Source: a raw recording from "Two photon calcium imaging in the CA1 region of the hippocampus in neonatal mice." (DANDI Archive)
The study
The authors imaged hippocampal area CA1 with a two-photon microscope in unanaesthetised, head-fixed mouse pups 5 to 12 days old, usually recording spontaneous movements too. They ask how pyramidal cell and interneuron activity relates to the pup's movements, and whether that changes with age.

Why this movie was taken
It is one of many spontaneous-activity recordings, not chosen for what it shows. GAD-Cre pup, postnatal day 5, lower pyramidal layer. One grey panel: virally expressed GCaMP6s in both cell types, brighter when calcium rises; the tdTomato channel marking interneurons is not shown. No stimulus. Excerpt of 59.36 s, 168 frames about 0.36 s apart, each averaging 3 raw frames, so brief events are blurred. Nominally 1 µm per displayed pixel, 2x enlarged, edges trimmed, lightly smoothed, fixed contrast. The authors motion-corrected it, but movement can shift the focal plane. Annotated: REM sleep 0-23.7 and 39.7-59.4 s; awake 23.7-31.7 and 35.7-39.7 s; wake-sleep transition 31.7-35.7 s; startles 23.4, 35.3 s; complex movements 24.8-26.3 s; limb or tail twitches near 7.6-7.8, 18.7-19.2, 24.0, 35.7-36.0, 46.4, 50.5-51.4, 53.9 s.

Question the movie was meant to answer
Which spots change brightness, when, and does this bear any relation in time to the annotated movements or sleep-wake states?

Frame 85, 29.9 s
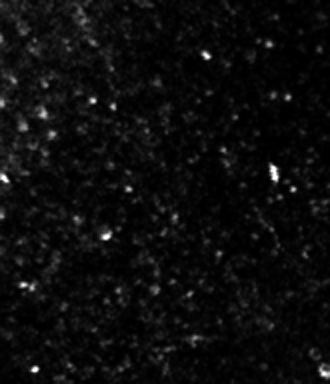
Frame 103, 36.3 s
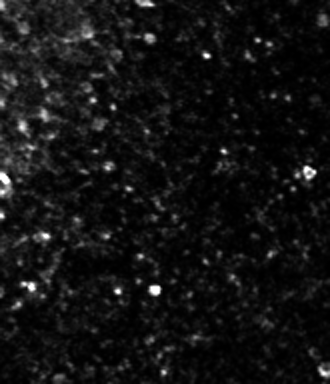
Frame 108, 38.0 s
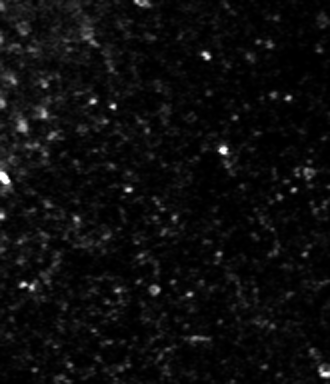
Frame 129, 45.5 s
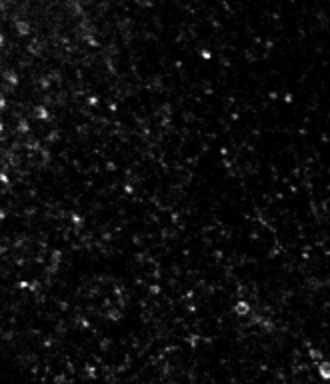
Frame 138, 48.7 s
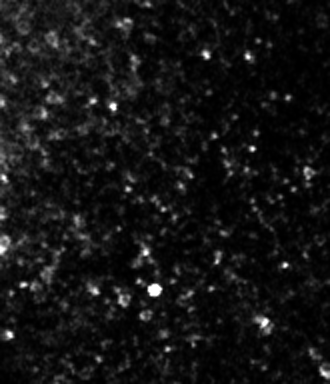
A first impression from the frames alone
One edge cell is strongly active after three sets of marked movements but not in the two bursts without a movement just before them. Seen: this profile is bright from the startle and waking movements (about 24-30 s), saturates after the startle and forelimb twitch (36.3 s, still bright at 38.7 s), and saturates again at 50.8 s, within about 0.3 s of twitch onset and before the layer-wide rise at 51.2 s. It stays near its usual level in bursts one and four. In burst two a ring-shaped soma touching it brightens, and this looks like a separate cell. The notes link the edge cell only to bursts three and five. Inference: it may receive sensory feedback or a motor-related signal more strongly than its neighbours. It does not respond clearly to the twitches at 7.6, 46.4 or 53.9 s, so it may prefer large or particular movements. Three events in one cell could be chance, and a cell on the trimmed edge is vulnerable to movement, although steady references and several seconds of brightness argue against displacement alone at 36-39 and 51-54 s.

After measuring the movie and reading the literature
Edge cell often flashes after the pup moves
In one minute from a five-day-old mouse pup, one hippocampal cell brightened soon after 5 of 10 sets of body movements and took almost no part in 2 large bursts with no movement just before them, but it ignored the other 5 sets, twice brightened with no new movement, and fits what chance sparse participation among many cells would also give.

Tests that came out against the wider claim come first. If some cells belonged to movement-linked bursts only, more spots than chance should join at least two such bursts and no movement-free one. They do not: 21 of 263 here against 19 expected, 59 of 190 against 57, and 20 of 309 against 21. The whole session, the untrimmed field and the tdTomato channel are also needed and are not available.

What is seen is one elongated cell cut by the left edge, separable from a ring-shaped soma touching it. It has three large rises: during the waking movement (25.2 s), after a startle and twitch (35.5 s), and after multi-limb twitches (50.8 s). In bursts one and four its rim rises only 122 and 65 units, against 809-1097 in the large events. In the two later bursts it rises one frame before most of the field.

The first reader missed two small responses, to the twitches at 46.4 and 53.9 s, outside any burst. These strengthen the link with movement. Against it, the cell followed only 5 of 10 movement sets. It ignored the startle at 23.4 s, the two-limb twitch at 24.0 s and the twitches near 7.7 and 19 s, and rose at 37.3 and 56.9 s with no new movement. Movement was neither sufficient nor necessary.

Leaving out one onset that is probably bleed-through, 5 of 7 onsets fall in movement windows covering 17% of the clip, shift p 0.012. The value depends on the window (0.012-0.054), is uncorrected, and 6 of 147 spots do as well. Absence from bursts one and four is ordinary: 146 of 263 spots share it.

Could the processing produce this? Not the rises themselves: image shift is 0-0.1 px at the later ones and references are steady. But clipping hides the true sizes and any response at 51.4 s; averaging three raw frames makes the one-frame lead coarse; edge trimming removes part of the cell; and a one-minute excerpt with few bursts can make chance look like selectivity. The plane moved at 25-26 s, so that onset is insecure, though brightness outlasted the displacement.

My reading is an ordinary movement bias in this single cell, about 55%, with chance participation about 40%. Sensory feedback, a motor signal, cell type and preference for large movements are untested. The source paper already reports movement-driven CA1 activity at this age and plots the proportion of movement-associated cells. Neonatal rat work shows somatosensory input evoking hippocampal events in about a third of trials, and events without movement. What is left as new is one suggestive cell.

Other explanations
1. Chance sparse participation (about 40%). For: burst membership counts match independent membership in 3 of 3 movies tested; 146 of 263 spots are absent from bursts one and four; of 14 spots in bursts three and five, 8 are absent from one and four; 64 of 263 show the opposite pattern; post hoc choice. Against: 5 of 7 onsets after movement, 2 of them (46.6, 54.4 s) outside any burst.
2. Image or focal displacement as the whole account (about 3%). For: edge cell, real displacement at 25-26 s. Against: no shift at the other rises, steady references, decay over seconds. Axial movement within single raw frames cannot be excluded.
3. Ring-soma or neuropil bleed-through (about 2% for the main events, likely for burst two). Against: little ring or background change at 25.2, 46.6, 54.4, 56.9 s.
4. Preference for large movements: the 3 big events follow complex, startle or multi-limb movements and the 2 small ones follow twitches, but the startle at 23.4 s and two-forelimb twitch at 24.0 s gave none (+3). Unresolved.
5. Interneuron: compatible with the main account; tdTomato not shown, so not testable.

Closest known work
Nearest: PMC9363116 (opened, passages): same dataset, age and method; movement-activated pyramidal cells and interneurons, and the proportion of individually movement-associated cells. What is left as new: only the contrast of one cell between bursts with and without movement, which is not above chance as a class here.
PMC10217913 (opened, passages): neonatal rats P5-6; somatosensory stimulation evokes early sharp waves in about 33% of trials at 188 ms mean delay, and these can also arise without movement. Same: unreliable responses, a possible feedback route. Differs: LFP and multiunit, anaesthetised, no single cells.
PMC9762703 (opened, passages): two-photon CA1 network bursts in developing mice, mostly under nitrous oxide; no movement-selective cells in the passages read.
PMC4995095 (search abstract only, not opened): infant rat brainstem gating differs between wake movements and twitches.

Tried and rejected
Displacement as full cause (registration, reference spots, template similarity). Ring-soma bleed-through as full cause (NMF, upper rim). First registration failed on a library argument and was rerun. A peak-pixel trace caught only 3 hits of 5 onsets because of saturation and bleed-through, p 0.027. Movement-burst cells as a class: rejected by the size-keeping null. The 6 of 8 onset count was replaced by 5 of 7. Searches found no paper on cells joining movement-linked but not movement-free bursts; a limited search. Not runnable: whole session, untrimmed field, tdTomato.

